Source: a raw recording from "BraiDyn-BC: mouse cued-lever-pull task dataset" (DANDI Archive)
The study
25 water-restricted, head-fixed mice were trained over 15 sessions to pull a lever with the right forelimb within 1 s of a tone and hold it for water, during wide-field imaging. The collection was made to relate cortex-wide activity to movement and to behavioural change during learning.

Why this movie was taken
One excerpt of many, not chosen for its content. Awake male VGluT1-Cre::Ai162 mouse VG1-GC#51, training day 14. GCaMP6s in excitatory neurons, through intact skull; population calcium, not single cells. Olfactory bulbs top, visual cortex bottom, left hemisphere left. Left panel: blue-excited fluorescence. Right: blue minus violet dF/F against each pixel's 25th percentile in this clip, -4.7% (black) to +32.7% (white); brighter = more active, some vessel signal may remain. 199 frames, 0.3 s apart, each averaging 9 raw frames; 0-59.4 s; no scale. Tones (0.2 s): 3.9, 10.1, 19.4, 27.0, 37.1, 48.4, 56.6 s. Water: 10.6, 20.0, 27.7, 37.6 s. Lever pulls: 4.1-5.3, 10.3-11.7, 12.7-13.5, 14.1-14.5, 19.7-20.8, 27.4-29.6, 31.0, 32.6, 37.3-38.2, 42.7-43.5, 48.9-49.4, 51.7, 58.2-58.9 s; licks accompany most pulls.

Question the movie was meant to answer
Does cortical activity change around tones, pulls, licks and water, or at other times, and where, and do the hemispheres differ?

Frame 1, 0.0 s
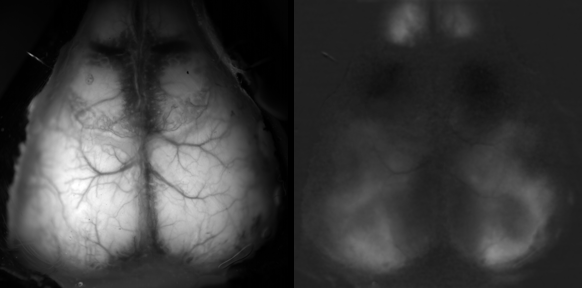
The excitatory neurons of this mouse's dorsal cortex carry GCaMP6s, which brightens when spiking lets calcium in, so each patch reports the summed activity of many cell bodies and their neuropil, with a decay of roughly a second. Behind the olfactory bulbs lie the frontal motor areas, then sensorimotor cortex for limbs, mouth and whiskers, with retrosplenial cortex along the midline and visual areas at the back. In other work, callosal axons and shared arousal inputs keep the two hemispheres largely in step, while a right forelimb pull should draw most on left motor cortex. By day 14 the mouse has probably linked tone, pull and water, so the test is whether these events recruit cortex, and on which side.

No tone or pull has come yet, but the cortex is not silent. Posterior visual cortex is active on both sides; on the right it forms a band curving around a quieter centre, perhaps higher visual areas around V1. The olfactory bulbs are also raised, possibly with sniffing, and about equally on the two sides: the left looks stronger only because the dimmer right bulb is damped in the corrected signal. Frontal motor cortex sits lowest on both sides, and retrosplenial cortex is quiet. This looks like spontaneous, arousal- or vision-related activity with the motor areas at rest, though residual blood signal could contribute.

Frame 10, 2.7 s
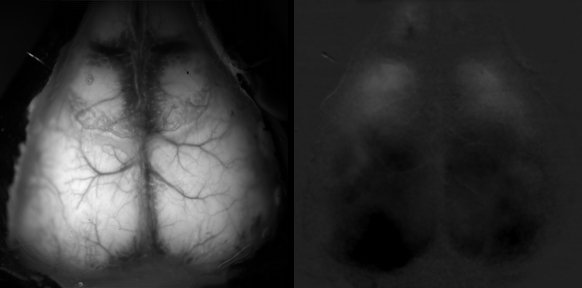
Cortical activity swings from back to front more than a second before the first tone, with no pull or lick logged and the load sensor below its session average, so the change is internally driven or tied to small unrecorded movements. Posterior excitatory neurons quieten first: most of the visual signal drops within 0.6 s, while the band on the right outlasts the left. Sensorimotor cortex also dips, then at 1.5-1.8 s a lateral patch, probably whisker or other somatosensory cortex, brightens briefly on the left only, as touch or whisking on the right side of the body might cause.

Frontal motor cortex becomes active at 2.1 s, left first, is up on both sides by 2.4 s, and stays up at 2.7 s. Left visual cortex meanwhile sinks to the bottom of the scale, with a weaker, later dip on the right, so the hemispheres share the swing but differ in timing and depth. Small face or limb movements, or readiness to act, could drive the frontal rise; uncorrected blood signal may deepen the visual trough. The bulbs fade too.

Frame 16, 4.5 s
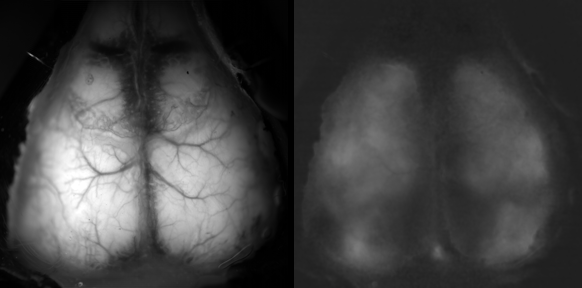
Excitatory activity spreads across most of the dorsal cortex on both sides once the tone (3.9 s) and the first pull (from 4.1 s) arrive. Frontal motor and sensorimotor areas brighten together by 4.2 s and further by 4.5 s. With 0.2 s between cue and movement and 0.3 s frames, sound, motor command, limb feedback, licking and arousal cannot be separated. The breadth suggests movement and arousal rather than a purely auditory response. Medial sensorimotor cortex is somewhat more active on the left, as a right-forelimb pull might cause, but the right lateral cortex is also strongly engaged.

Part of the pattern began before the tone: the frontal rise faded from 3.3 s, the left lateral somatosensory patch returned at 3.0 s, and lateral visual areas recovered from 3.6 s as the left trough shrank. Retrosplenial and medial visual cortex lag. A small posterior midline spot appears at 4.2 s, possibly labelled cortical axons in the colliculus, or a sinus-related blood signal.

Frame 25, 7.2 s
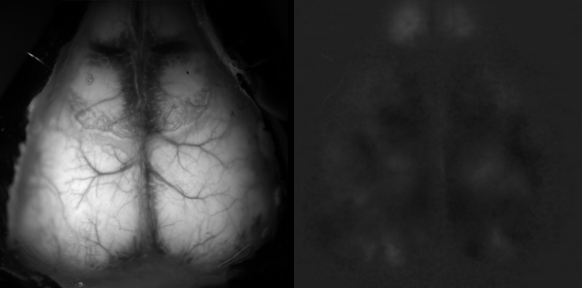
The cortex comes down from the pull from front to back. Excitatory activity stays broad at 4.8 s, but as the lever is released (5.3 s) frontal motor cortex is already fading on both sides, and by 6.0 s it is quiet. Medial sensorimotor patches, probably limb and trunk areas, last to about 6.6 s, compact on the left and broader on the right. Visual cortex also lingers, forming a ring around a quieter centre on the left at 6.0-6.3 s. GCaMP6s decay slows every fade, so the regional differences suggest that motor drive ended first while limb feedback, posture or arousal continued. By 7.2 s little remains in either hemisphere.

The olfactory bulbs do the opposite, rising on both sides by 5.1 s, about 1 s after the pull began and before release, peaking near 6.0 s and still raised at 7.2 s. In awake mice, bulb population calcium follows sniffing (PMC3610170). The mouse had licked during this pull without getting water, so sniffing in search of it is possible, but breathing was not reported.

The posterior midline spot lasts only as long as the pull: it loses about 80% of its signal between 5.4 and 5.7 s, while neighbouring cortex barely dims. That is too fast for GCaMP6s decay in collicular axons, and sideways brain movement is too small to produce it, which leaves a movement-linked change in blood or focus.

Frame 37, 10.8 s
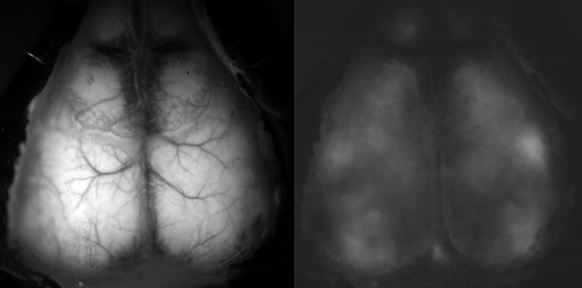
Somatosensory cortex becomes active well before the second tone (10.1 s), with no pull logged. The olfactory bulbs fade and visual cortex dips on both sides by 7.8 s as a lateral patch, probably whisker or face cortex, appears on the right. A broader left one follows at 8.4 s, peaks near 9.0 s and fades, while the right persists. Whisking or grooming-like face movement could drive this, with unequal touch on the two sides. Frontal motor cortex rises more slowly on both sides and is clear by 9.6 s, so, as at 2.4 s, activity with low visual signal precedes the cue; two cases cannot show anticipation.

After tone, pull (10.3 s) and water (10.6 s), activity broadens across both hemispheres by 10.8 s, and visual areas reverse their dip. The strongest patch is right lateral cortex, ipsilateral to the pulling limb, which suggests mouth or whisker input on top of arousal rather than limb drive alone. The midline spot returns too, fitting movement or blood signal.

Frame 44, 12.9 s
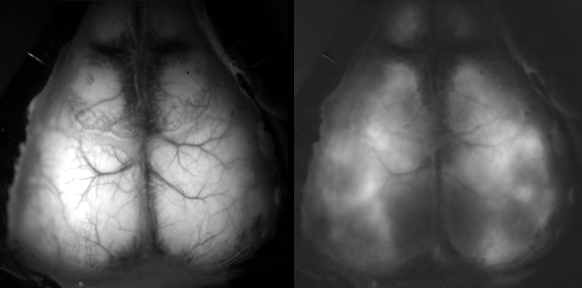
The cortex goes through two rounds of excitation, and the second needs no tone. During the rewarded pull, activity keeps building to about 11.4 s, mostly in right sensorimotor cortex, while a left lateral patch, probably whisker cortex, dips. Drinking, posture or left-limb use could cause this bias, which is opposite to that expected from the right forelimb alone. After release (11.7 s), frontal motor cortex has faded by 12.0 s while sensorimotor cortex persists, as after the first pull. The olfactory bulbs rise again on both sides from 11.1 s, before release and now after water, which weakens the idea of searching for missed reward.

Licking restarts at 12.3 s, when lateral cortex, probably mouth or whisker areas, brightens slightly while frontal cortex is still low. By 12.6 s, around the uncued pull (12.7 s), frontal and sensorimotor areas reignite on both sides. At 12.9 s activity is the strongest so far, and the left has largely caught up, with a focus probably in forelimb cortex and a band beside whisker cortex. Movement and licking, with arousal, therefore seem a better explanation than sound. Retrosplenial and medial visual cortex stay lower, and the midline spot is still faint as this pull begins.

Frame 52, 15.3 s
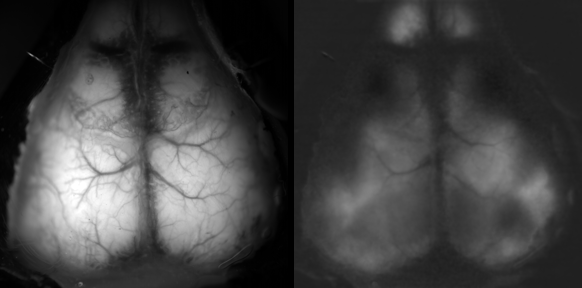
The cortex peaks during the uncued pull and then winds down, and the next pull (14.1-14.5 s) does not reignite it. Frontal and sensorimotor neurons are still strongly active at 13.2 s and dimmer by 13.8 s. Through the second pull the signal only holds or sinks, longest in right sensorimotor cortex, so a lever movement alone does not set the response size. Licking stopped as this pull began (14.1 s), so less licking could explain the difference, as could a smaller effort or falling arousal.

After release, lateral frontal cortex drops sharply on both sides by 15.0 s and is darker still at 15.3 s. Limb and trunk areas linger, while medial visual cortex recovers, more on the left. Lateral patches behind whisker cortex also stay active, strongest on the right.

The olfactory bulbs, already raised since 11.1 s, climb on both sides to their highest level so far at 15.0 s as frontal cortex falls; sniffing or a change in breathing is plausible. The midline spot flares in each pull, strongly at 13.2 s and weakly at 14.4 s, and is faint between them. It follows the lever more closely than the cortex does, as expected of a movement-linked change in blood or focus.

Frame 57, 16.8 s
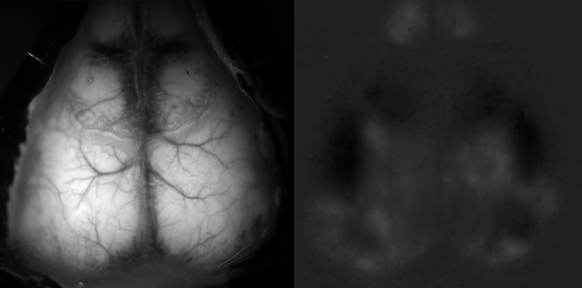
With no tone or pull, the cortex settles from its active bout into quiet, and the lateral sensory areas overshoot. Lateral cortex, probably mouth or whisker cortex, falls below its resting level on the left from 15.6-15.9 s and on the right mainly by 16.5-16.8 s, so the hemispheres share the fall but the left leads. A pause in licking or whisking could remove its sensory drive, with inhibition deepening the drop; blood signal left after strong activation is an alternative. Lateral frontal cortex is also low, easing slightly by 16.8 s on the left.

Medial sensorimotor cortex fades more slowly. On the right, a ring around a quieter centre, probably in limb or trunk cortex, outlasts its surroundings; on the left only a small patch beside the lateral trough remains. This again fits posture or limb feedback continuing after motor drive ends. Visual areas keep weak patches around quiet centres on both sides. The olfactory bulbs fade steadily from 15.0 s and are only slightly raised by 16.8 s, ending an elevation of more than 5 s that spanned two pulls, so it was not a brief response to one release.

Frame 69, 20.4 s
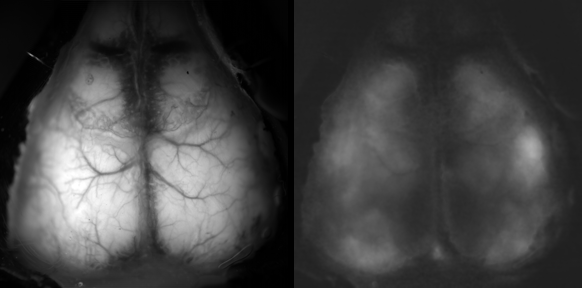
Frontal and lateral cortex switch on again about 2 s before the third tone (19.4 s), with no pull or lick logged. As the olfactory bulbs fade and the lateral troughs recover at 17.1-17.4 s, frontal motor cortex begins to rise, left first, and is active on both sides by 18.0 s. A left lateral patch, probably whisker or mouth cortex, brightens at 17.7 s and fades before a stronger right one lights up at 18.3-18.6 s, while visual areas sink. At 19.2 s a band joins frontal and lateral cortex in both hemispheres. This is the third frontal rise with low visual signal before a cue; anticipation is possible, but unlogged whisking or mouth movement, unequal on the two sides, fits the lateral signal too.

Tone, pull (19.7 s) and water (20.0 s) then mainly redistribute activity. By 20.4 s frontal cortex has eased, visual areas have rebounded on both sides, and medial sensorimotor cortex has joined, more on the left, as right-forelimb use would predict. Right lateral cortex still dominates, probably reflecting face or mouth input. The midline spot returns with the pull by 19.8 s, along with sharp vessel edges, again marking movement rather than local cortical activity.

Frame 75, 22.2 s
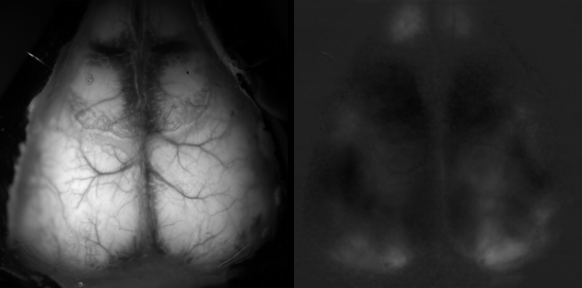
The cortex shuts down from front to back as the rewarded pull ends (20.8 s). Around release, medial sensorimotor cortex, probably limb and trunk areas, briefly joins in on both sides while the right lateral face or mouth focus weakens. Frontal motor cortex has largely faded by 21.3 s and falls below rest on both sides by 21.9-22.2 s. Limb and trunk areas fade more slowly, longest on the right, consistent with feedback or posture outlasting motor drive.

Lateral cortex, probably whisker or mouth areas, overshoots again: a trough opens on the left from 21.3 s and a weaker one on the right by 21.9 s. This repeated left lead suggests a reproducible post-movement state, from lost sensory drive, inhibition or residual blood signal. Visual activity withdraws to posterior bands, strongest on the right.

The olfactory bulbs rise on both sides from 20.7 s, about 1 s after the pull began and just before release, and stay raised; a change in breathing or sniffing remains plausible.

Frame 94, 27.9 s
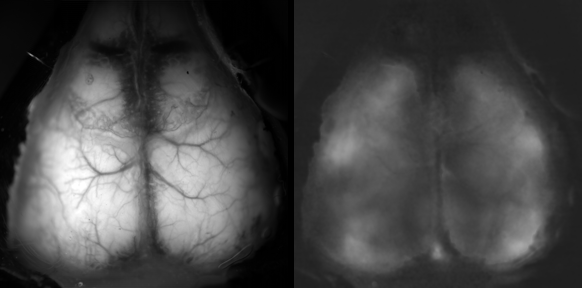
The cortex passes from quiet, patchy activity into a bilateral burst once tone (27.0 s), pull (27.4 s) and water (27.7 s) arrive. Left visual activity fades by 24.0 s while a right posterior patch persists, and frontal and lateral cortex sink into a broad bilateral trough at 24.6 s. At 25.2 s the left visual area is in a trough of its own while a right lateral patch, probably whisker or mouth cortex, brightens; by 26.1 s a left counterpart is stronger. With no pull logged, unequal whisking or face movement could explain this alternation.

Medial frontal cortex, probably secondary motor, rises weakly on both sides from 25.2 s and holds to the tone, while limb cortex stays low, mainly on the right. Readiness without limb movement is possible, but right visual cortex is active and retrosplenial cortex mildly raised, so a frontal rise does not require low visual activity. Lateral frontal cortex is still near rest just after the tone and rises only by 27.6 s, with the pull, so here it follows movement better than sound.

By 27.9 s frontal, limb and lateral cortex are all active; the left lateral focus, low at 27.0 s, now slightly exceeds the right, so right dominance is not fixed. The olfactory bulbs, below rest from 25.2 s, recover, and the midline spot returns with the movement.

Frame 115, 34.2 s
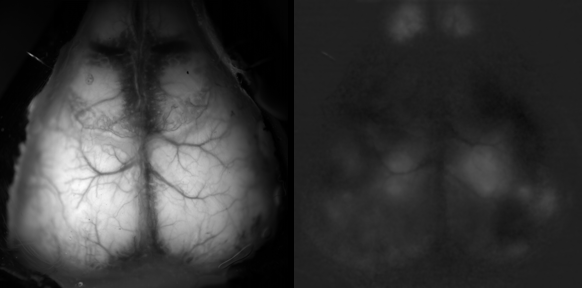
The cortex stays engaged after reward, with limb cortex outlasting frontal motor cortex and reigniting around brief uncued pulls. During the long rewarded pull, medial sensorimotor areas join on both sides by 28.8 s. By 30.0 s, just after release (29.6 s), frontal cortex has faded and the left whisker region is lower, while right limb or trunk cortex persists.

Around the pulls at 31.0 and 32.6 s, limb cortex strengthens again. A compact left focus, probably forelimb cortex, stands out by 32.1 s and is brighter at 33.0 s, as right-forelimb use predicts. It precedes the second pull, and the mouse licked from 30.9 to 32.8 s, so licking, reaching movements too small to register or preparation may contribute. The equally engaged right side suggests posture or whole-body movement too. Left visual cortex peaks near 31.5 s and fades as this builds.

By 34.2 s most activity has collapsed, leaving limb patches, larger on the right. Lateral frontal cortex is deepest below rest on the right, so left-led troughs are not a rule. The bulbs were already rising by 28.5 s, about 1 s into the pull and well before release, so release does not trigger their activity.

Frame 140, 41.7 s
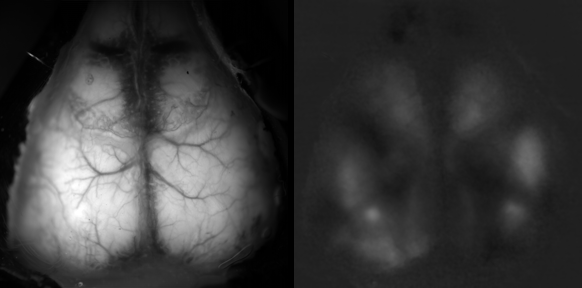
The cortex runs through another quiet-burst-quiet cycle, then builds a sensory-frontal pattern without a cue. After the brief pulls, limb activity collapses and lateral cortex, probably whisker or mouth areas, falls well below rest on both sides by 35.4 s. Frontal motor cortex is weakly raised bilaterally by 36.6 s, before the tone (37.1 s), while visual areas are low, although the left brightens by 37.2 s. Tone, pull and water bring broad activation by 37.8 s, with the left lateral focus strongest. By 39.3 s frontal cortex is at or below rest, right limb or trunk cortex lingers and the bulbs are raised again. Whisker, mouth and forelimb areas then sink into a deep trough on both sides at 39.9 s.

By 41.7 s medial frontal cortex and lateral foci are active on both sides, the lateral one stronger on the right, while limb cortex stays low. This is 1 s before an uncued pull (42.7 s), so the frontal rise is not specific to coming tones. The body is nearly still, with the load sensor at a tenth of its session average, so preparation or a small movement such as whisking could explain it. Left posterior visual cortex is active as well, again showing that visual quiet is not required. The bulbs have dipped slightly below rest.

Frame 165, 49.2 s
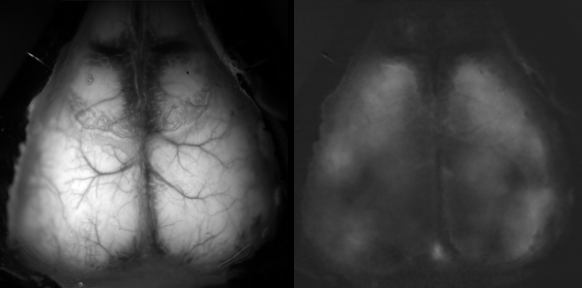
The cortex repeats its burst and front-to-back shutdown around an uncued pull, then enters its clearest split yet between motor and sensory areas. At 42.9 s frontal, limb and lateral cortex are active on both sides without a tone. By 44.1 s, after release, frontal motor cortex is quiet while sensorimotor and visual areas linger; by 45.0 s most areas have dipped below rest. At 45.9-46.2 s left visual cortex briefly lights up as a ring around a quieter centre, with the olfactory bulbs still raised.

Frontal cortex then rises bilaterally by 46.5 s and strengthens by 48.0 s, before the tone (48.4 s), while limb, whisker and left visual cortex fall far below rest near 47.4 s, the left whisker trough lasting longest. The body is nearly still, so waiting in readiness is plausible, with inhibition or lost sensory drive; in a delayed-licking task, mice suppress orofacial sensorimotor cortex as premotor areas become active (PMC8285666). Blood signal could deepen the trough.

Right after the tone, at 48.6 s, lateral frontal cortex doubles on both sides and lateral mouth or whisker cortex joins it, before the lever moves (48.9 s). This is the clearest sign so far of a cue-linked motor command, though face movement is not excluded. During the pull activity spreads by 49.2 s, still strongest frontally and fairly symmetric; the troughs largely fill, and a right posterolateral patch and the midline spot appear.

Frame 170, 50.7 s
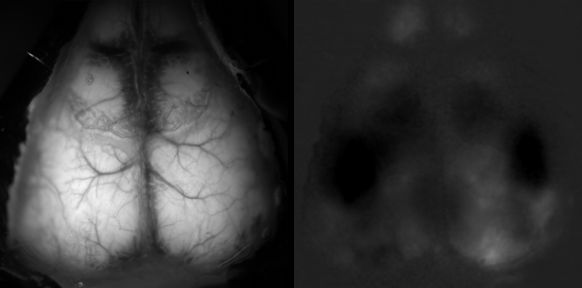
The cortex shuts down from front to back again, this time after a cued pull that earned no water, so reward is not needed for the sequence. Around release (49.4 s) frontal motor activity is already weakening, and by 49.8 s only small medial patches remain. Limb or trunk cortex meanwhile peaks, more strongly on the right, and visual areas brighten on both sides. Feedback or posture probably outlasts motor drive here too. The olfactory bulbs rise on both sides from 49.5 s, and the midline spot fades by 49.8 s.

Lateral cortex, probably whisker or mouth areas, then falls below rest in both hemispheres from 50.1 s, reaching deep troughs by 50.7 s, larger on the left. Because these areas were only modestly active during this pull, the troughs do not simply scale with preceding activation. Licking ended at 49.2 s, so a pause in licking or whisking, or active inhibition, fits better. The blue-excited fluorescence falls as much as the corrected signal, so the violet subtraction does not create the trough, though blood signal may contribute. Left visual cortex fades while a right posterior patch persists.

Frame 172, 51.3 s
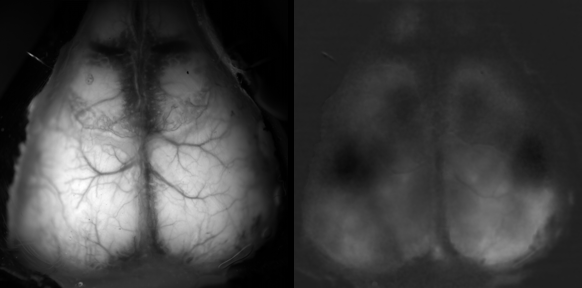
The cortex switches abruptly from post-pull quiet to a broad bilateral rise that starts before the uncued pull (51.7 s), so neither sound nor the logged lever movement can have triggered it. At 51.0 s the lateral whisker or mouth areas are still deep below rest on both sides, and left visual cortex has sunk into a trough of its own. By 51.3 s that visual trough has reversed, visual and posterolateral areas are active in both hemispheres, most strongly on the right, and the lateral troughs have shrunk.

Frontal motor cortex rises only weakly, around a still-low centre on each side, so this onset is led from the back, unlike the earlier frontal rises before tones. With no licks logged and body movement below its session average, arousal, an eye movement or visual input seems likelier than whole-body movement or motor preparation alone. The midline spot, which has flared with each sustained pull, reappears in the same frame, so a small limb movement may already be under way before the lever registers it; vessel outlines suggest that blood signal adds to the rise. The olfactory bulbs fade on both sides.

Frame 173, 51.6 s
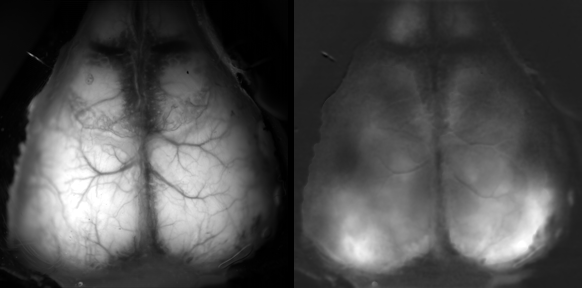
Visual cortex on both sides now surges into one of its strongest responses of the movie, while frontal motor cortex stays only modestly active. In one 0.3 s step, excitatory activity climbs steeply across V1 and the lateral visual areas together, to roughly 20-28% above baseline, strongest in a left posterolateral focus and a longer right band that is probably higher visual cortex. The blue-excited fluorescence brightens almost as much, so violet subtraction does not create the rise. The midline spot weakens as this activity grows, so the two do not share one cause, though sharper vessel outlines still suggest some blood signal.

Limb and medial frontal cortex rise more modestly, and the whisker or mouth troughs have filled to slightly above rest on both sides. With no tone or licks, and with the pull (51.7 s) beginning around this frame, an eye movement, a visual input or a shift in arousal fits better than forelimb drive. In other work arousal briefly depolarised V1 but hyperpolarised a secondary visual area (PMC5883328), so a surge across both argues against arousal alone. The olfactory bulbs also rebound on both sides, perhaps through sniffing.

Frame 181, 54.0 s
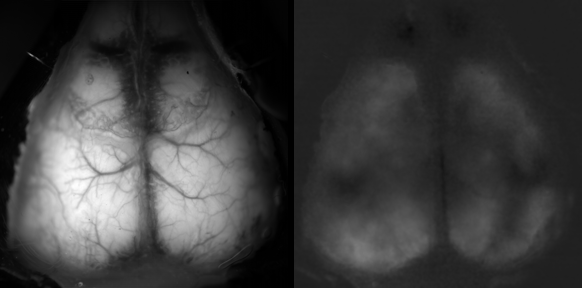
The visual surge peaks, spreads and decays, and frontal motor cortex then becomes active again without a cue. At 51.9 s, around the uncued pull, limb and medial frontal cortex join in on both sides, but visual cortex dominates. The right posterolateral band is near its peak, whereas the left focus enlarges until 52.5 s, reaches the top of the scale across V1 and its surroundings, and then exceeds the right, so the hemispheres share the event with different timing. By then lateral frontal cortex is below rest, so this strong visual activity does not reflect uniform cortical arousal; visual input or an eye movement could contribute, though neither was recorded.

Limb cortex fades by 52.8-53.1 s while whisker or mouth troughs deepen again, the left more. Visual cortex dims more slowly, partly through GCaMP6s decay, and a quieter stripe separates the right visual patches by 54.0 s.

Frontal cortex rises weakly from 53.1 s and on both sides by 53.4 s, with left forelimb cortex briefly joining. Spontaneous readiness or unlogged movement is possible, with the next tone still about 3 s away. The olfactory bulbs, raised through 52.8 s, drop slightly below rest by 54.0 s.

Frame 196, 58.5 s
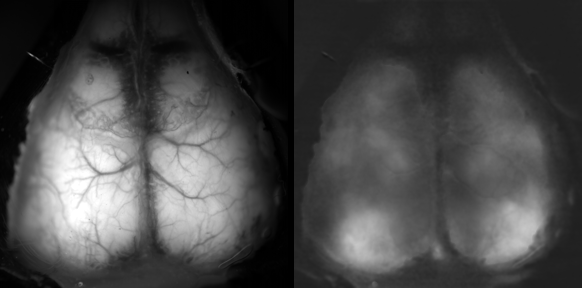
The last tone (56.6 s) separates sound from movement for the first time: cortex quietens after it, then reactivates around the late, unrewarded pull (58.2 s). Frontal motor cortex is active on both sides from 54.6 to 56.7 s, but drops to about half by 57.0 s and is nearly quiet by 57.6 s. The tone alone therefore evokes no sustained broad response here, supporting movement and arousal as drivers of the earlier bursts. The frontal rise also did not lead to a prompt pull, and the load sensor shows the mouse almost still from 54 to 58 s, so it probably reflects waiting or small face movements rather than a committed command.

Before the tone, visual cortex falls into bilateral troughs at 54.6 s, deeper on the right, then recovers while limb cortex stays low and lateral foci appear by 55.5 s. Posterolateral visual patches strengthen by 57.6 s, before the pull, and visual cortex dominates both hemispheres at 58.5 s with modest frontal and limb activity. This resembles the 51.6 s surge, so visual input, eye movement or arousal may again contribute. The bulbs recover from below rest, and the midline spot returns with the pull, marking movement.

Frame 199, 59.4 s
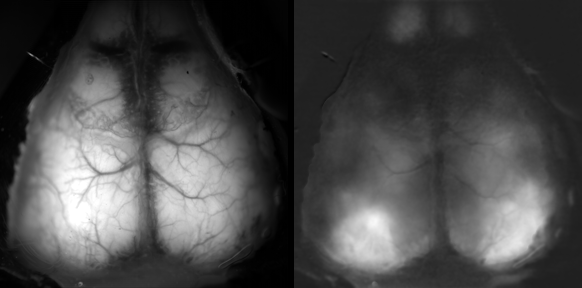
The cortex ends the movie by shutting down from front to back around the late, unrewarded pull, while visual cortex stays strongly active. Limb cortex strengthens slightly on both sides at 58.8 s. Once the lever is released (58.9 s), frontal motor cortex dims by 59.1 s and is close to rest by 59.4 s. Limb or trunk cortex lingers, more broadly on the right, as in earlier pulls, and the left whisker or mouth region begins to sink.

Visual cortex, V1 included, keeps brightening to about 59.1 s and holds on both sides, with a compact left focus and a longer right band. As in the 51.6 s surge, it outlasts frontal activity, so visual input, eye movement or a regional arousal effect fits better than motor drive. The olfactory bulbs rise on both sides by 59.1 s, about 1 s after the pull began, probably with altered breathing or sniffing. The midline spot fades meanwhile, so it cannot account for the sustained visual signal.

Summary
Excitatory neurons across this mouse's dorsal cortex work as a loosely coupled bilateral network, with frontal motor, limb, whisker or mouth, and visual areas active in shifting combinations. GCaMP6s shows spontaneous activity throughout, starting with visual cortex before any event (0.0 s). Broad bursts accompany pulls, with or without a tone: 4.5, 10.8, 12.9, 27.9, 37.8 and 42.9 s, with the strongest sensorimotor activity near 12.9 s. Most bursts then shut down from front to back. Frontal motor cortex fades around release, while limb or trunk cortex lingers, often longer on the right. Lateral whisker or mouth cortex commonly falls below rest afterwards (16.8, 35.4, 39.9, 50.7 s). Between bouts, frontal cortex often rises before a cue (2.4, 9.6, 18.0, 46.8 s), but also without a coming one (41.7 s), even when the body is nearly still. Late in the movie, visual cortex, V1 included, surges around two unrewarded pulls (51.6-52.5 and 58.5-59.4 s). Motor drive, sensory feedback and arousal probably combine, but these signals cannot separate them.

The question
Partly answered. Activity changes around pulls, mainly in frontal, limb and lateral cortex on both sides (4.5, 12.9, 27.9, 42.9 s), but not every pull reignites it (14.1-14.5 s). Activity also changes with no logged event (0.0-2.7, 25.2, 46.8 s). Tones differ in effect: after the 48.4 s tone frontal cortex doubled before the lever moved (48.6 s), whereas after the missed 56.6 s tone it dimmed, so sound alone gave no sustained broad response. Water is not required for the burst or shutdown (49.2-50.7 s); its own effect cannot be isolated. Licking accompanies most bursts and led the one at 12.6 s, but the visual surge at 51.6 s came without it. The hemispheres share most events but differ in strength and timing. Left forelimb foci appear at 12.9 and 33.0 s, yet right lateral cortex dominates at 10.8 s, so no consistent contralateral bias emerges.

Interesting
1. The olfactory bulbs repeatedly brighten within about 1 s of the start of a pull, often before release, and peak as frontal cortex fades (5.1, 11.1, 20.7, 28.5, 59.1 s). The two bulbs are about equal once display damping of the dimmer right one is allowed for. Sniffing or altered breathing could link them. I am fairly sure of the timing, less of the cause. Recording respiration and blocking the nostrils in turn would test this.

2. Whisker or mouth cortex falls far below rest after modest activity (50.7 s), so the trough may reflect inhibition or lost sensory drive. The blue-excited fluorescence itself falls, so violet subtraction does not create the trough, but residual blood signal could deepen it, and the scale floor hides its true depth. Whisker video, imaging of inhibitory neurons and a calcium-insensitive fluorophore would help.

3. Visual cortex surges while frontal cortex is weak or at rest (52.5, 59.4 s), suggesting eye movement, visual input or regional arousal. I am moderately sure it is neural: the uncorrected blue fluorescence rises almost as much, and the surge persists as the movement-locked midline spot fades. Pupil and eye tracking, darkness, and retinotopic mapping would separate these explanations.

